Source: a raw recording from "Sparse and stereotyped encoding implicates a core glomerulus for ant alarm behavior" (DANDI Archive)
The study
The authors image odour-evoked calcium responses in the antennal lobe, the brain's first smell centre, of living clonal raider ants (Ooceraea biroi), and ask how alarm pheromones are represented across glomeruli and how alike this is between individuals.

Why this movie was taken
It is one of many recordings (alarm pheromones, general odorants, paraffin oil control) from several ants, in the unilateral alarm pheromone set; it was not chosen for what it shows and may be uneventful. A worker 97-104 days into adulthood expresses GCaMP6s in olfactory sensory neurons (ObirOrco-QF2, 15xQUAS-GCaMP6s; also ie1-DsRed), whose axons end in glomeruli; brightness rises with calcium. 3% 6-methyl-5-hepten-2-one is given from 2.3 to 7.3 s. Right antennal lobe, up lateral, right anterior, though the picture may be rotated or mirrored. Left: fluorescence, dim planes brightened. Right: largest dF/F among planes against the first two volumes, black 0% or less to white +150%; falls are not shown, and movement or depth drift can cause speckle, patches or bright edges. Two-photon maximum projection of 8 of 33 planes, 15 µm apart (35-140 µm deep), so depth is lost. 40 volumes, about 1.2 s apart, 0-47.18 s; 0.385 µm per pixel. Sideways shifts were cancelled per plane; bleaching and depth drift were not corrected.

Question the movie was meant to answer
Does fluorescence in the antennal lobe change around this odour presentation, and if so where, when and for how long?

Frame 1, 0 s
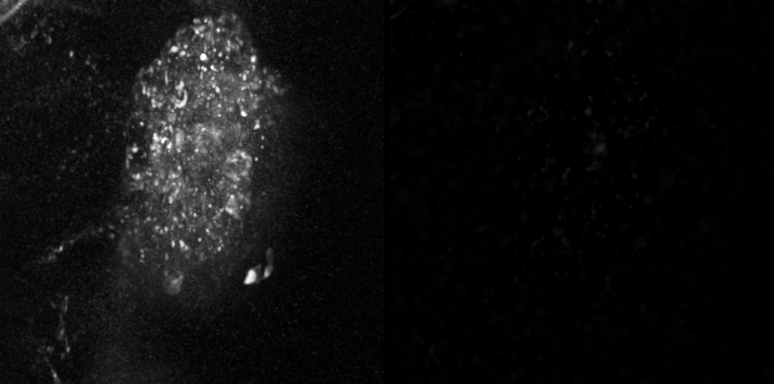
The antennal lobe is where an ant's smell signals first enter the brain. Olfactory sensory neurons in the antenna carry odorant receptors with the co-receptor Orco, and their axons converge on glomeruli, balls of neuropil where they synapse onto projection neurons and local interneurons. From work in other insects, each glomerulus collects axons sharing a receptor type, so an odour's identity is written as which glomeruli light up; clonal raider ants have about 500. GCaMP6s sits only in the sensory neurons, so a rise here would report calcium entering their axon terminals as spikes arrive, the input to the lobe rather than its output.

Before odour, the lobe is at rest. Its oval neuropil is outlined by resting GCaMP6s, with dense bright puncta, probably axon varicosities or aggregated indicator, and a few rounded, rimmed units that look like glomeruli toward one side. The dF/F map is nearly black, with a faint smudge near the lobe's middle; since this volume helps define the baseline, that shows little beyond small fluctuation or noise. The compact bright bodies outside the lobe stay dark in the map and may not be sensory axons. The ketone alarm pheromone arrives at 2.3 s, testing which terminals respond.

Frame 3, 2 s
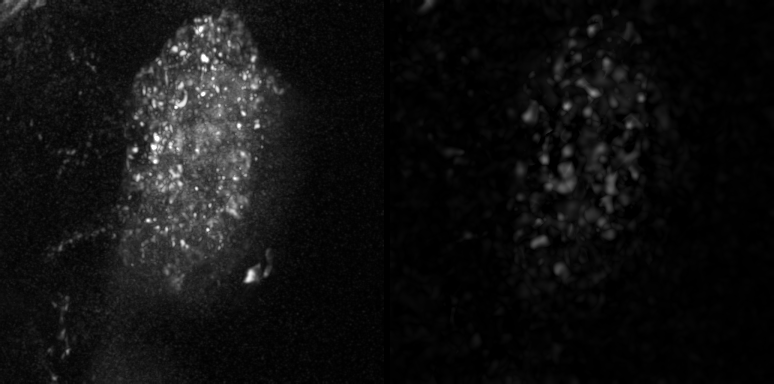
The lobe changes abruptly just as the odour is due, but much of this is probably the brain shifting in depth rather than sensory terminals filling with calcium. The dF/F map, almost black through the first two volumes, now carries modest patches scattered across nearly the whole neuropil, with no single glomerulus standing out. In the resting GCaMP6s signal, the rimmed glomeruli along one side lose their crisp outlines and many puncta are rearranged. The bright bodies outside the lobe look different too, and a fibre at the far edge of the field also appears in the map. Calcium entry should brighten terminals without redrawing the anatomy.

This is also the first volume outside the baseline, so ordinary variation shows more. The ketone has only just been switched on, and early input could be mixed in. True odour responses should stay within the same compact glomeruli and grow over the next volumes.

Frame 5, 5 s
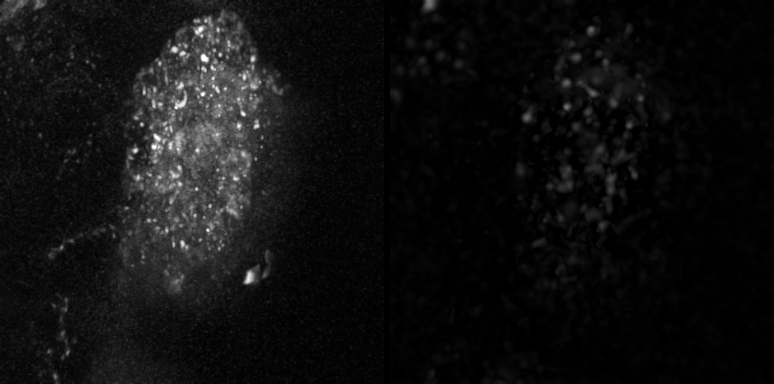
The sensory terminals still show no clear, sustained ketone response, although the odour remains on. The scattered dF/F patches kept their places and strengthened a little at about 4 s, then faded together across the lobe by 5 s, the cluster near the middle and the patch toward one end losing most of their signal.

A brief calcium rise that adapts could do this, but a response to one odour would more likely pick out some glomeruli than dim so many scattered spots at once. Meanwhile the fibre at the field's far edge brightens in the map and new spots appear in tissue outside the lobe, which suggests that the brain is still moving in depth and has probably slid partly back toward its baseline position.

One broad, faint patch within the lobe, roughly glomerulus-sized, persists while its neighbours fade. Weak input there is possible; it would need to outlast this movement and decay after the odour ends at 7.3 s.

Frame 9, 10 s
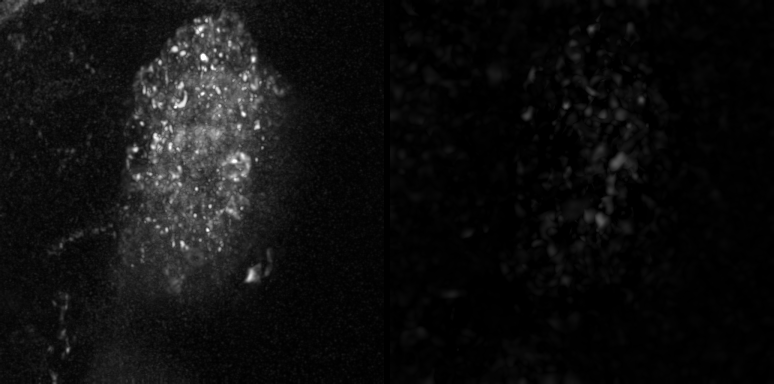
The ketone pulse ends at 7.3 s without a clear wave of calcium entering the sensory terminals during it. Through 8 s the same scattered dF/F spots hold with only small fluctuations, then most weaken together by 10 s. The faint glomerulus-sized patch I flagged earlier sinks with them, so it gives little support for a sustained input. The edge fibre fades from the map over the same volumes, which fits the brain sliding back toward its starting depth.

Against that fading, the rimmed glomerulus at the lobe's side begins to brighten. Blurred and about 15% dimmer than at the start for much of the pulse, it regains its starting fluorescence at 8 s and exceeds it by about 14% at 10 s, with a crisp outline. The return of the tissue explains the recovery but not readily the overshoot, so calcium may be entering its terminals. The delay does not rule out the odour: in another recording from this ant, glomeruli answering 4-methyl-3-hexanol also brighten only 4 to 5 s after the nominal onset.

A second compact patch appears farther along the same side at 10 s. If calcium is responsible, both should persist while the rest of the lobe stays near baseline.

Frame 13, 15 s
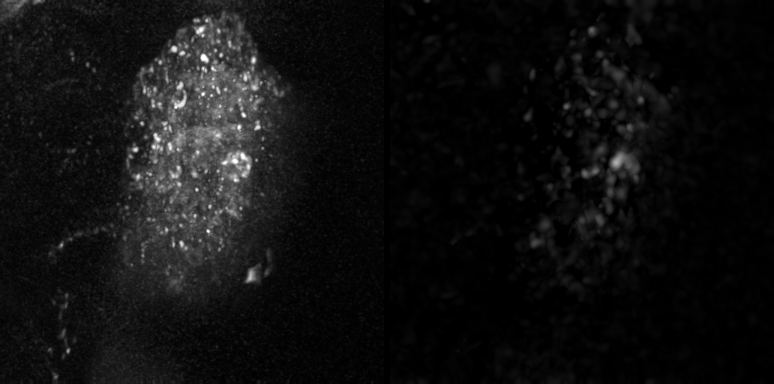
The glomerulus with the bright rim now gives the best evidence of calcium in sensory terminals, though it comes late. From 11 to 12 s most scattered dF/F spots sink close to baseline, so the brain has come back near its starting depth, yet this glomerulus is about a quarter brighter than before the odour, and by 13 s more than a third brighter. It fills out into a rounded, partly ringed patch beside a brighter lobe. A simple return to the starting depth should have brought it back to its starting level too. Lingering ketone or slow, continued firing could sustain calcium after the pulse, although a small local depth offset that sharpens the rim could add to it.

The second patch behaves differently: it peaks at 11 s, then weakens steadily and blends into its neighbours by 15 s. Clearing calcium could decay like this, but its gain in fluorescence was slight, so movement is not excluded. By 15 s spots have returned along much of the lobe while the rimmed glomerulus and some puncta change appearance, suggesting renewed depth movement. The glomerulus's brightness in the map at 15 s is therefore less trustworthy than its isolated signal at 11 to 13 s.

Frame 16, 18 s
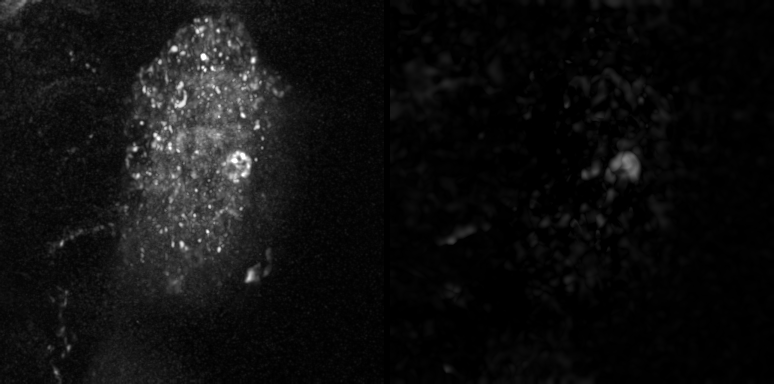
The rimmed glomerulus again separates from the rest of the lobe, which strengthens the case that its sensory terminals hold extra calcium, although the evidence remains ambiguous. The scattered dF/F spots strengthen together at 16 s, ease at 17 s and mostly collapse by 18 s. Such a shared rise and fall fits tissue moving through depth better than many receptor types firing in step. The rimmed glomerulus stays bright throughout, and its irregular patch rounds out to fill most of the unit at 18 s, just as its resting outline sharpens.

This is the second time the glomerulus has outlasted its neighbours, more than 10 s after the ketone ended. Slowly clearing odour or persistent firing could sustain it, but so could spontaneous activity. A fibre beside the lobe also emerges in the map from 16 s and remains at 18 s, so some displacement probably persists. Smooth decay with the rim still crisp would favour calcium.

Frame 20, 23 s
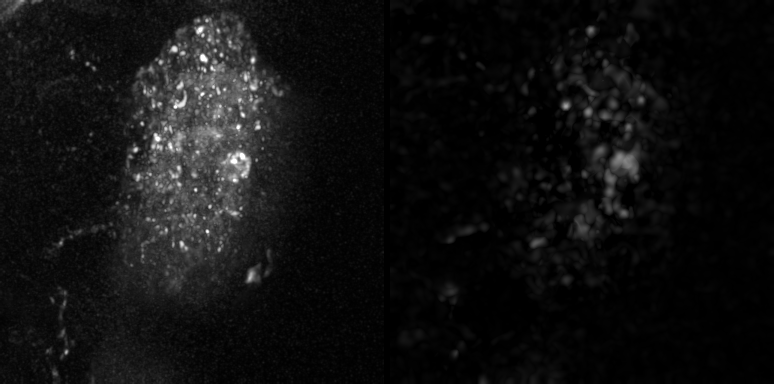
The rimmed glomerulus holds a steady plateau, as it might if its sensory terminals kept a tonic calcium load. From 18 to 22 s its resting outline stays crisp, its fluorescence stays close to one and a half times its starting level, and its dF/F patch settles into an arch along one side. Crowding of sensory axons at the rim could shape such a pattern; so could the particular slice through the unit.

At 23 s the rim loses some definition, and the patch dims slightly and turns irregular. The loss is only about 5%, and the glomerulus remains some 40% brighter than at its start. Depth therefore modulates the signal, but this dip is far too small to account for the whole rise. The plateau is long for a 5 s odour, so slowly clearing ketone, persistent firing or a change unrelated to odour all remain possible.

Spots elsewhere in the lobe build gradually from 19 s and are strongest at 23 s, including a chain beside this glomerulus. Many puncta are redrawn at the same time, so renewed drift is more likely than broad receptor input nearly 16 s after the ketone ended.

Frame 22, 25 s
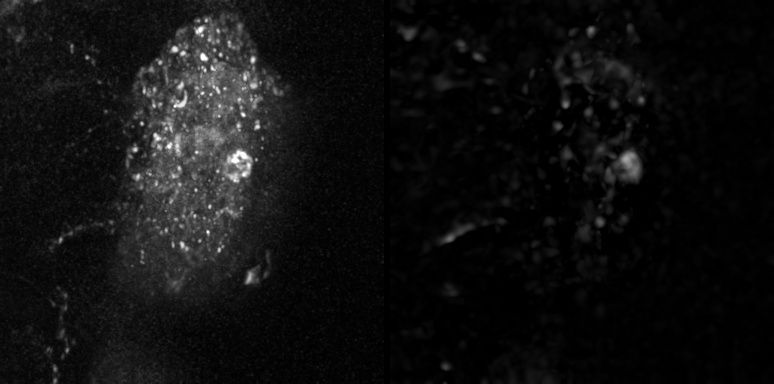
The rimmed glomerulus regains its crisp outline at 25 s and reaches its brightest so far, about 55% above its starting fluorescence. Its dF/F patch tightens with the rim from an irregular smear into a compact, rounded unit. The sharpening shows that depth still shapes what is seen, yet the signal stayed well above its starting level when the rim was softer, so calcium held in the sensory terminals probably lies beneath it.

The rest of the lobe does the opposite. The scattered spots and the chain beside this glomerulus hold or strengthen slightly at 24 s, then mostly fade within one volume. This repeats the change at 17 to 18 s, so the brain is probably shifting between depths, one favouring the spots and another this glomerulus.

The return to baseline depth is incomplete: the fibre beside the lobe brightens steadily through 25 s, and faint patches appear in tissue outside the neuropil. A residual offset could therefore add to the glomerulus too. Nearly 18 s after the ketone ended, the link to the odour rests on when the rise began, not on this volume.

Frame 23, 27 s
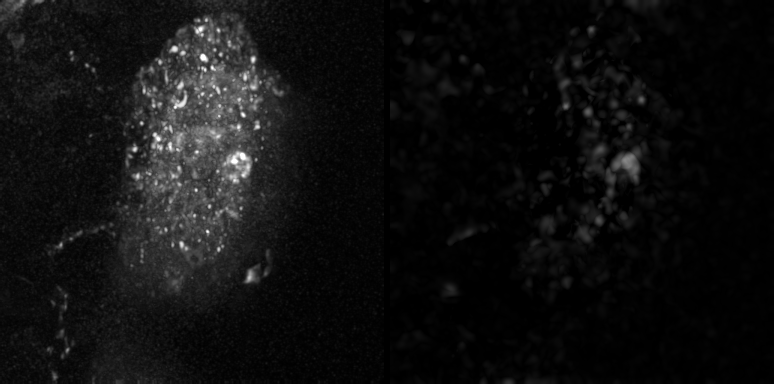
The rimmed glomerulus changes its outline within one volume, probably because a slightly different slice of it is now sampled. It loses some of its crisp ring, its fluorescence slips from about 55% to 45% above the start, and its dF/F patch changes from a rounded unit into an arch, keeping one side bright while the other sinks. Calcium decaying in axons that share a receptor type would more likely dim the whole unit than empty one side this fast. The signal that remains at both apparent depths is what a sustained calcium rise beneath the movement would leave.

The rest of the lobe shows little net change about 19 s after the ketone ended. The chain beside the glomerulus and some spots toward the far end of the lobe strengthen a little while others weaken, so there is no broad recruitment of sensory terminals. The fibre outside fades sharply, which again points to tissue moving through depth.

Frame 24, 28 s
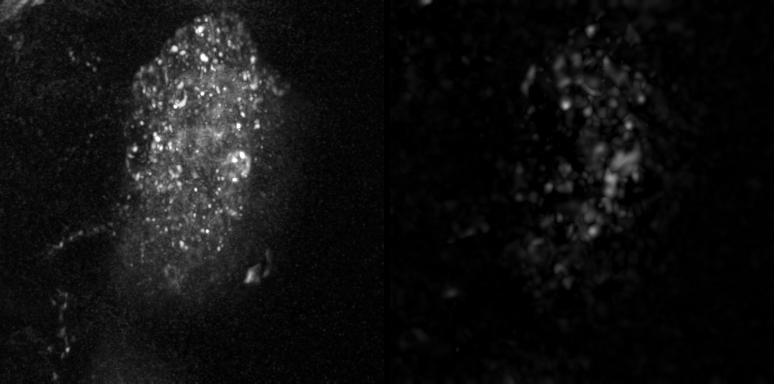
The lobe shifts clearly in depth at 28 s, and no new glomerulus responds to the ketone, which ended about 21 s ago. Several other units along the opposite edge and toward the far end of the lobe now show hollow, rimmed outlines in resting GCaMP6s. Calcium can brighten axons that are already in view, but it would not readily bring whole outlines up together, so a different depth of neuropil is probably being sampled.

The dF/F map changes with the anatomy. Spots spread across more of the lobe, an elongated patch appears at its opposite edge, and the chain beside the first rimmed glomerulus strengthens. That glomerulus goes the other way: its arch flattens into an oblique wedge as its ring becomes less even, and its fluorescence falls from about 45% to 30% above its starting level. The fibre outside fades further.

The anatomy now resembles that at 8 s, when the glomerulus was no brighter than at the start. Most of the present excess therefore cannot be put down to this displacement alone, and calcium still raised in its terminals fits better.

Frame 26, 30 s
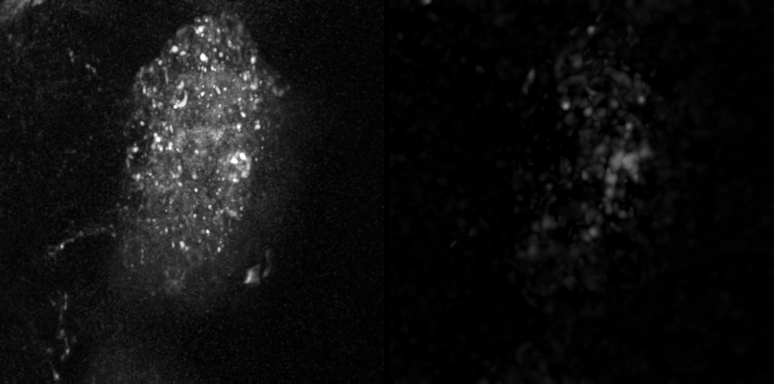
The lobe's scattered signals rise and fall together again, as moving tissue would make them do, with no new set of sensory terminals joining in more than 22 s after the ketone ended. Through 29 s the spots hold and a few strengthen slightly; by 30 s most have dimmed within one volume, especially toward the edge opposite the rimmed glomerulus. Terminals serving many receptor types would be unlikely to lose calcium in step, so the brain is probably sliding part of the way back toward its starting depth. The sharper fibre beside the lobe, now almost absent from the map, fits this.

The rimmed glomerulus keeps its signal while others fade, remaining about a third brighter than before the odour. Its patch fills out slightly at 29 s, then becomes irregular and extends outward at 30 s, instead of rounding up as it did at 25 s. The chain beside it dims yet persists. A simple switch between two depths would not give these different shapes, so a range of depths or some tilt is likelier, with sustained calcium in this one glomerulus probably underneath.

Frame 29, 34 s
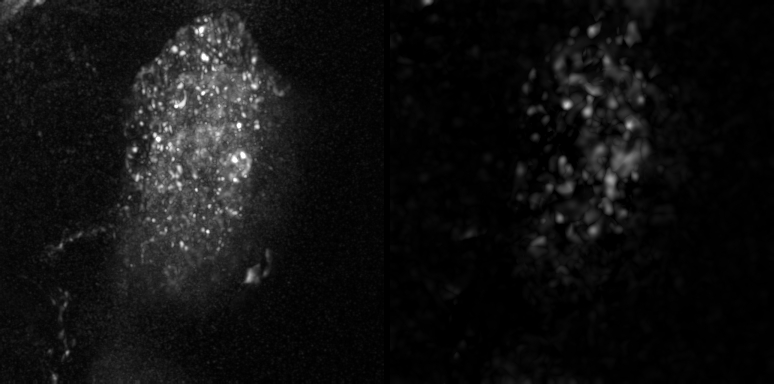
The lobe departs further from its baseline anatomy, and no additional sensory terminals show a rise that can be linked to the ketone, now off for nearly 27 s. The scattered dF/F spots build gently through 31 and 33 s, then jump at 34 s across most of the neuropil, including many along the edge opposite the rimmed glomerulus. Several resting puncta fade or rearrange in the same volume, and faint signal appears beyond the lobe's tip, so displaced tissue remains likelier than many receptor types firing together.

The rimmed glomerulus again goes the other way: its patch, compact at 31 to 33 s, becomes dimmer and more diffuse at 34 s while the chain beside it brightens, and its fluorescence drops from about 40% to 30% above its starting level. The fibre beside the lobe returns faintly to the map as the spots grow, whereas earlier it tended to oppose them. That supports tilt or a range of depths over a two-position switch. Spontaneous calcium activity in some terminals could still be hidden within this movement.

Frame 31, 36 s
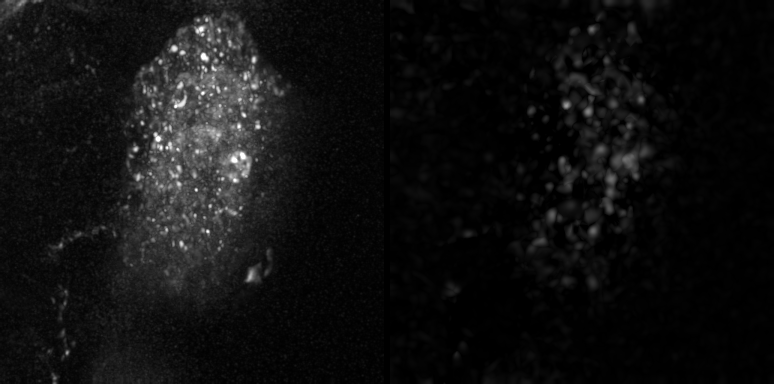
The lobe slides part of the way back from its displaced state about 28 s after the ketone ended, and no further sensory terminals join in. The scattered dF/F spots that jumped at 34 s mostly keep their places while weakening at 35 s and again at 36 s, with those along the edge opposite the rimmed glomerulus losing most. GCaMP6s could decay over such a time as calcium is cleared, so the pace alone does not decide the cause. Many separate spots fading together while some resting outlines shift still favours tissue returning through depth.

The rimmed glomerulus holds its resting fluorescence, still about 30% above the start, but its dF/F patch shrinks and loses about a quarter of its signal, nearly as much as its surroundings. Its sustained rise may therefore be starting to wane, although the movement blurs the comparison. The chain beside it dims but remains. A few spots toward the far end of the lobe persist, so the return is uneven, as tilt would predict.

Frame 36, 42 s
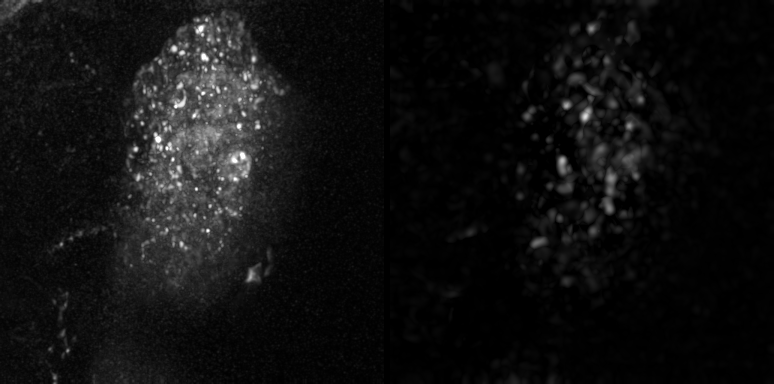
The scattered signals in the lobe ebb and rebuild once more, about 35 s after the ketone ended, which still looks more like movement than a broad sensory response. The dF/F spots sink further at 38 s, then many return in their old places by 39 s and strengthen unevenly through 42 s. An elongated spot toward the edge opposite the rimmed glomerulus, another nearer the lobe's tip and the chain gain most. This climb is slower than the jump at 34 s, so spontaneous calcium in a few terminals is possible, but recurrence at the same sites, with the outside fibre reappearing from 38 s and weakening by 42 s, fits slow, tilted drift.

The rimmed glomerulus does not join either swing. Its fluorescence stays close to 30% above the start, and its dF/F signal, already weaker than at its height, holds nearly level from 38 to 42 s even as the patch spreads and loses its compact shape. Its ring stays recognisable while its inner puncta change. A level that persists through these shifts fits calcium that is still raised but waning in its terminals, seen in changing slices.

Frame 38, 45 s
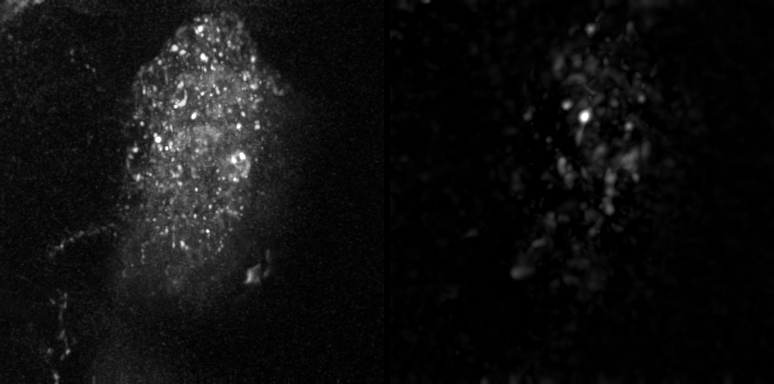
One small site in the lobe now parts company with the rest, but it looks like a single punctum rather than a glomerulus answering the ketone, which ended about 38 s ago. This spot, already raised at 42 s, brightens through 44 and 45 s to become the strongest in the dF/F map, and a distinct bright punctum now stands at the matching place in resting GCaMP6s. It measures only a few micrometres, and a short streak trails from it, so it may be a swelling on a sensory axon. Spontaneous calcium in that axon is possible, but so is the swelling moving into focus.

Most other spots hold at 44 s and then dim at 45 s, including the elongated one toward the opposite edge, while the chain weakens but persists. A new patch appears toward the lobe's far end as the outside fibre fades, so uneven drift continues. The rimmed glomerulus stays diffuse and does not recover its compact patch, even though its inner puncta shift again.

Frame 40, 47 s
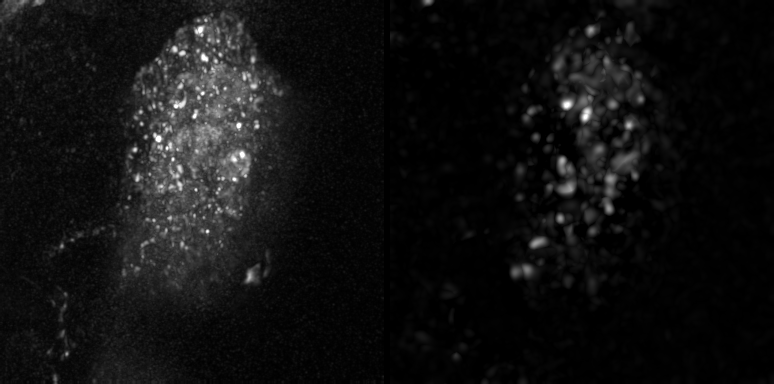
The lobe ends with the most widespread rise of the recording, about 40 s after the ketone stopped, and it is probably another shift in depth. Change is modest at 46 s, then dF/F spots strengthen within one volume across most of the neuropil and toward its far end. The resting puncta rearrange, a hollow outline at the opposite edge fades, and faint spots appear outside the lobe, which favours movement over many receptor types firing together.

The punctum I singled out at 45 s now looks less special: a neighbour becomes equally bright, while the punctum's streak fades and its shape elongates, as it might if a varicosity passed through focus.

The rimmed glomerulus, now a dim, oblique wedge, has fallen to about 15% above its starting fluorescence. Overall, it rose from about 8 to 10 s, stayed highest from 18 to 25 s and has since declined, with depth shifts superimposed. That is probably a slow calcium rise in the sensory terminals of one glomerulus after the ketone, although movement keeps it from being certain. The scattered spots show no convincing odour response, and weak changes or responses between the sampled planes cannot be excluded.

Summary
Olfactory sensory neurons in the antenna send their axons to glomeruli in the antennal lobe, where they contact projection neurons and local interneurons. GCaMP6s in the sensory neurons reports calcium entering those axons, the lobe's input.

The lobe was at rest at 0 s. At 2 s, as the ketone was due, weak dF/F spots appeared across the neuropil, but puncta and glomerular outlines changed too, and most spots faded by 5 s. From 8 to 10 s one rimmed glomerulus, about 12 µm across, began to brighten. At 11 to 13 s, with the rest of the lobe back near baseline, it stood a quarter to a third above its starting fluorescence. It stayed roughly 40 to 55% above from 18 to 25 s, then declined to about 15% by 47 s. Spots elsewhere rose and fell together, with marked rises around 23, 34 and 47 s, as the anatomy changed. Uneven movement through depth probably explains those spots, and it also altered the shape of the glomerulus's signal, but it does not readily explain that glomerulus's whole rise.

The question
The movie gives a probable but not certain answer. Fluorescence does change in one glomerulus: it rises from about 6 to 7 s after the nominal odour onset, is highest 11 to 18 s after the pulse ended, and is still slightly raised at the end. Compared with early volumes showing the most similar anatomy, it is up to half again as bright, while sampled discs elsewhere change by less than a fifth over that time. In another recording of this ant with the same ketone, the same glomerulus rises by about 30% over a similar period, and a similarly placed ring in a second ant rises by about a third. With 4-methyl-3-hexanol it does not rise in this ant, although two other sites respond clearly within about 5 s of the nominal onset. A third ant given the ketone was not clear. The rise at 2 s is probably movement: it comes with altered anatomy and is earlier than the responses seen in this ant with hexanol. The widespread spots at 34 and 47 s come far too late for a simple odour response. Depth shifts change this glomerulus strongly in the other recordings too, and no paraffin oil recording was compared, so a link to the ketone is likely rather than shown. Weak or unsampled responses elsewhere cannot be excluded.

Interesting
First, the rimmed glomerulus rises slowly and stays raised for more than 30 s, far longer than the 5 s pulse. Its sensory axons might keep firing, or ketone might linger on the antenna; focal change contributes as well. My confidence in a calcium rise is moderate. Repeated ketone and paraffin oil trials with finer depth sampling and a calcium-insensitive reference would test it.

Second, this glomerulus has a bright rim and a few intense inner puncta. I am fairly sure of the pattern, not its cause: sensory axons may crowd the periphery, with large varicosities or aggregated GCaMP6s inside. Fixed tissue stained for GCaMP6s and a synaptic marker could tell.

Third, a beaded fibre and compact bright bodies lie outside the lobe throughout. The fibre could be a stray sensory axon, and the bodies labelled cells, but tracheal autofluorescence or DsRed bleed-through are possible. My confidence in any identity is low; tracing them in fixed brains, with reporter-free controls, would help.

